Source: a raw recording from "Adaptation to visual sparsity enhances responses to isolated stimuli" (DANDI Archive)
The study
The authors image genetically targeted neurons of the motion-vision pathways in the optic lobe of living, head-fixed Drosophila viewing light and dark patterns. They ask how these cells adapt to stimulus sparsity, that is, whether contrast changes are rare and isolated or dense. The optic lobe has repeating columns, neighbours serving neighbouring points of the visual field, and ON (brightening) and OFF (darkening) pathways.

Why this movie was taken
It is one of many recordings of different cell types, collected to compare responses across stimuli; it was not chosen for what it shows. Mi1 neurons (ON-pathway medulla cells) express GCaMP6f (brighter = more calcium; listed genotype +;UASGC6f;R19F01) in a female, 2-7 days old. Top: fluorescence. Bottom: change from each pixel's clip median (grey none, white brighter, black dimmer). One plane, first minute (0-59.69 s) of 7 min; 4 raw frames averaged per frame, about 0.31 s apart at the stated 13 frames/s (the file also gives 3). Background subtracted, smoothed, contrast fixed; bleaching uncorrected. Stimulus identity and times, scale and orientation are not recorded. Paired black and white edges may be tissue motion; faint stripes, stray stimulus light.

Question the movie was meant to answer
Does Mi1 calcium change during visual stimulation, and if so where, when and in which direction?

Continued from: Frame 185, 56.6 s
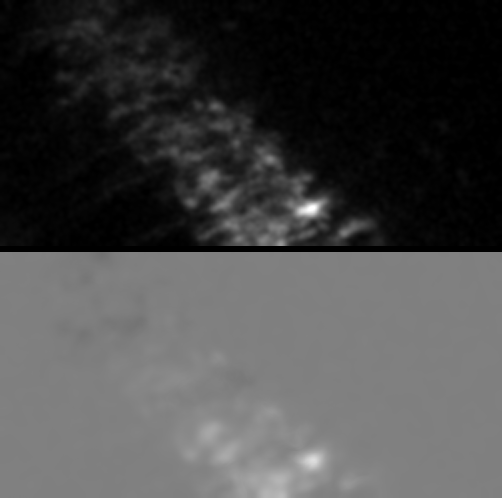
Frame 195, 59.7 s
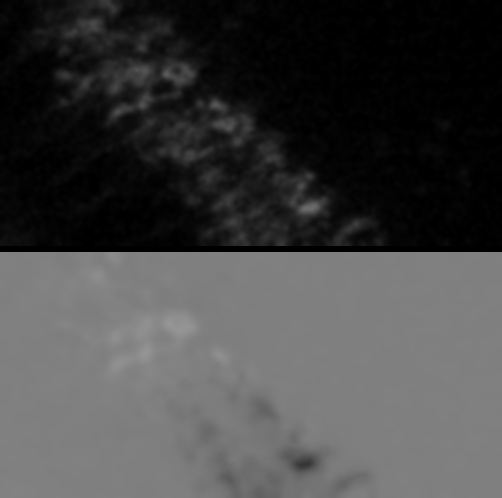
Mi1 neurons return to local activation after the fifth sweep toward the cut end, with the cut-end columns held low longest. Within about 0.6 s, by 57.2 s, the brightest varicosity falls from high to well below median, and its isolated neighbour drops too. Both stay low through 59.1 s, then partly recover by 59.7 s. Meanwhile a middle group rises by 58.2 s in both varicosity rows, eases, rises weakly again at 59.1 s and is slightly below median by 59.7 s, as the dimmer-end columns nearest it become active. Small patches of brightening, each lifting L1 inhibition locally, would explain this. The cut end also stayed low after the sweeps near 32 and 44 s but was active soon after the first, near 8 s, so a fixed refractory state is unlikely.

Over this minute, Mi1 calcium therefore changes in both directions: two near-simultaneous surges, then ordered sweeps that alternate in direction, with local blocks between. Visual drive is the likeliest cause, but without stimulus times it remains an inference.

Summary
Mi1 neurons carry the ON signal column by column through the medulla. From other work, light quiets L1, lifting its glutamatergic inhibition, with GABAergic routes also contributing (PMC6845231), so Mi1 calcium rises and excites T4. Here GCaMP6f shows three patterns. Near-simultaneous surges fill most of the band at 0.3 and 4.3 s, with calcium low between and after them. Ordered sweeps then alternate in direction. They run from the dimmer end to the cut end at about 7.1-7.7, 19.7-20.0, 31.4-32.0, 43.7-44.3 and 55.7-56.3 s, and back from the cut end to the dimmer end at about 12.6-13.2, 25.2-25.8, 36.9-37.5 and 49.5-50.2 s. Each takes roughly half a second to cross. Between sweeps, blocks of columns rise and fall separately, sometimes in opposite directions, as at 16.3 s. Both varicosity rows usually change together, so the activity follows columns more than arbor layers. Whole-field changes followed by an edge or bar crossing back and forth could explain the first two patterns, but the stimulus is unknown.

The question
Yes, Mi1 calcium changes repeatedly and in both directions. It rises and falls across the band, in both varicosity rows and the fine fibres. Frames at 4.3 and 5.5 s show a broad rise and fall; 7.1-7.7 s and 55.7-56.6 s show sweeps one way, 12.9-13.5 s and 37.2-37.5 s the other; 11.7, 43.4 and 59.7 s show local differences. Recovery from low levels argues against bleaching, and tissue shifts smaller than a varicosity make movement an unlikely main cause. Two other Mi1 flies in this dataset show large events within about 0.7 s of the same times, with the same alternation clear in one and mostly visible in the other. A shared timetable points to the stimulus for the sweeps, rather than a spontaneous rhythm. The local blocks show no such consistent match, so their link to vision stays open. Below median is not necessarily below rest, and timings depend on the stated 13 frames/s.

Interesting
1. Sweeps alternate in direction, each direction recurring about every 12 s. The gap is about 5.6 s before each return sweep and 6.3-6.8 s after it. A bright edge or bar crossing back and forth, seen off the centre of its path, could explain this. The recurrence and direction are fairly certain, the cause is not. Compare with stimulus times and each column's mapped receptive field.

2. The cut end dips at 19.7 and 44.0 s, just before its sweep response, while its neighbours are active. This could be lateral inhibition, for example from GABAergic C2 cells, which pool several columns and restrain Mi1 (PMC13211874), or darkening ahead of the edge. I am unsure, since in other sweeps the cut end was already low or falling. Test with an isolated bright edge at several distances, then silence C2.

3. The brightest varicosity stays above its median for about 8 s from 7.7 s and 3.4 s from 17.2 s, but never for more than about 2.4 s afterwards. Slow adaptation is possible; changed local input is equally so. Confidence is low for adaptation. Repeat identical stimulus blocks through all 7 minutes, with a calcium-insensitive reference to check for bleaching and focus drift.

